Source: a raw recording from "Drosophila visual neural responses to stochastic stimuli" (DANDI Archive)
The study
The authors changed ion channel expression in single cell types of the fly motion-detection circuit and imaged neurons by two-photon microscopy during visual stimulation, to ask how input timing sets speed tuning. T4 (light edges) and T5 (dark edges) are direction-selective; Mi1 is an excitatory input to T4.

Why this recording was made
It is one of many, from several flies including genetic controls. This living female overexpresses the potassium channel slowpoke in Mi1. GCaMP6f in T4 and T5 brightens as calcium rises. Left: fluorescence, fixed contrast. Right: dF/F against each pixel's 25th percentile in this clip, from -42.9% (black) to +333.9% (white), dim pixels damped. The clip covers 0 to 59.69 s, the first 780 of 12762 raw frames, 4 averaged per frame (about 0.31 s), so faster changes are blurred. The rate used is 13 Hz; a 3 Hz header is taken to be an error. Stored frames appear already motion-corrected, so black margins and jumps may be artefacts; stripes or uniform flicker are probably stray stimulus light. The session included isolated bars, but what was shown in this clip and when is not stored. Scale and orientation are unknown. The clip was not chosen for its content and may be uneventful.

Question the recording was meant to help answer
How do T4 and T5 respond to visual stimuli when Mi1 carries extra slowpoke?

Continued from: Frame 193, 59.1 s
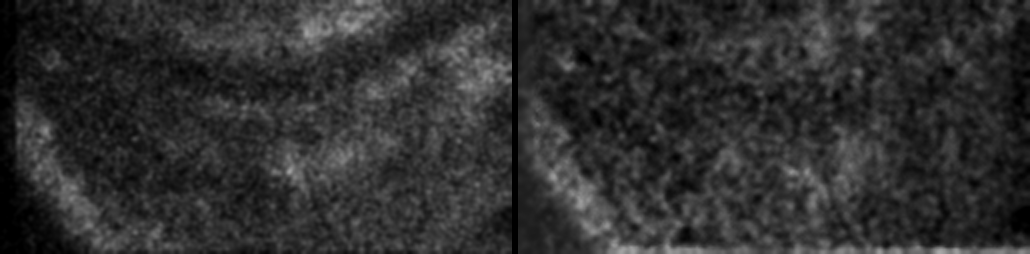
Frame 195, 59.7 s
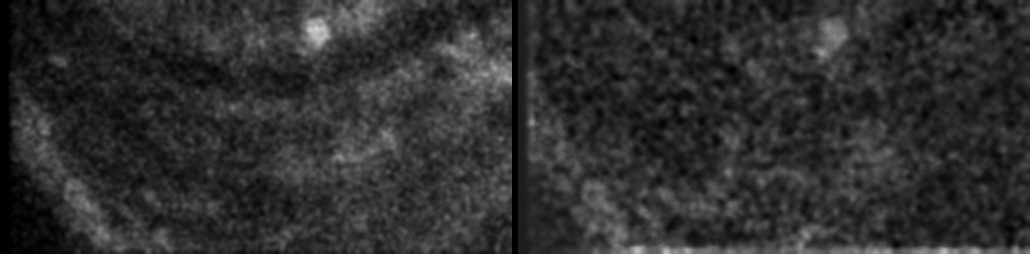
One compact site of T4 and/or T5 neurites in the upper band gains more calcium just as the clip ends, more than doubling by 59.7 s from about 50% above rest at 59.1 s. It lies in the same place as the compact site driven near 12 and 34.5 s, and again it follows the near-edge upper cluster. A lower site further from the tissue edge is also raised by about 35%, and the edge band is still up by nearly half, while the rest of the lower neuropil and the far side are near baseline. Stimulation reaching these columns in the same order would explain this, perhaps exciting one or a few tightly packed terminals or dendrites.

At 59.4 s the whole tissue jumps sideways, so the raised streaks along the middle band and central neuropil then are misregistration, gone once it returns. The site is bright in raw fluorescence but only moderate in dF/F, as expected where resting label is high. Its unchanged position argues for activity over a new structure entering focus, but no later frame can confirm it.

Across the clip, these cells gave brief, local responses separated by quiet, several in a repeated order. Without stimulus timing, T4/T5 separation or controls, these cannot reveal what slowpoke in Mi1 does.

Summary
T4 and T5 compare inputs from neighbouring points in the visual field and send direction-selective signals to the lobula plate; Mi1 excites T4. Here they rested near baseline calcium between brief local responses. A weak one came at 0.3 to 0.6 s. From about 8.3 to 12.6 s activity moved inward through the upper and lower bands and along an edge-side path. The far side then took over, peaking strongly at 14.5 to 14.8 s and resting by about 16.3 s. From 23.4 to 26.8 s activity again stepped along the edge-side path to a central patch, which peaked at 24.9 s. The longest strong response began on the far side at 32.6 s, crossed both bands together with the edge band, and faded by about 36.6 s. Further responses ran from 46.5 to about 49.5 s and from about 57 s to the end. Locality, order and small tissue drift fit retinotopic drive by moving stimuli; movement and focus altered mainly thin processes and the edge near 50 s.

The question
This movie does not answer it, but it limits one reading. Five other flies (two with slowpoke in Mi1, three genetic controls) rose in nearly the same windows, about 8 to 15, 23 to 27, 32 to 36, 46 to 49 and after 57 s, so the responses are very probably visual and the silences shared pauses, not a deficit. Some T4 and/or T5 neurites thus still respond strongly when Mi1 carries extra slowpoke. T5 lacks direct Mi1 input and could produce much of this, so T4's contribution is unproven. Direction, speed and polarity are not stored, response sizes were not compared between flies, and 0.31 s frames with GCaMP6f's own decay hide the fast timing slowpoke should alter.

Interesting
1. Three responses (9 to 12, 33 to 35 and 57 to 59.7 s) recruited the upper band in one order: near-edge part, then the farther compact site, with the edge band rising too. At 46.5 s the farther part led, by only about one frame. A stimulus crossing columns in either direction would explain this. I am fairly sure of the repeated order, less of the reversal. Opposite-direction edges and receptive-field mapping would test it.

2. A faint, even background was higher at about 16 to 22 and 36 to 46 s than at 2 to 8, 27 to 32 and 50 to 55 s. Both brighter periods also appeared in the other flies, one control only faintly. It adds similarly to dim and bright tissue, so it is probably display light. If so, responses at brightening could be mostly T4 and those at darkening (near 24 and 47 s) mostly T5. That is a guess; recorded stimulus luminance would settle it.

3. Upper and lower or central regions were active together at 24.9, 33.5, 47.4 and 57.2 s, yet decayed out of step. They may view the same part of the visual field, or hold dendrites and terminals of linked cells. The pairing is fairly sure, the cause is not. Sparse labelling would separate these.

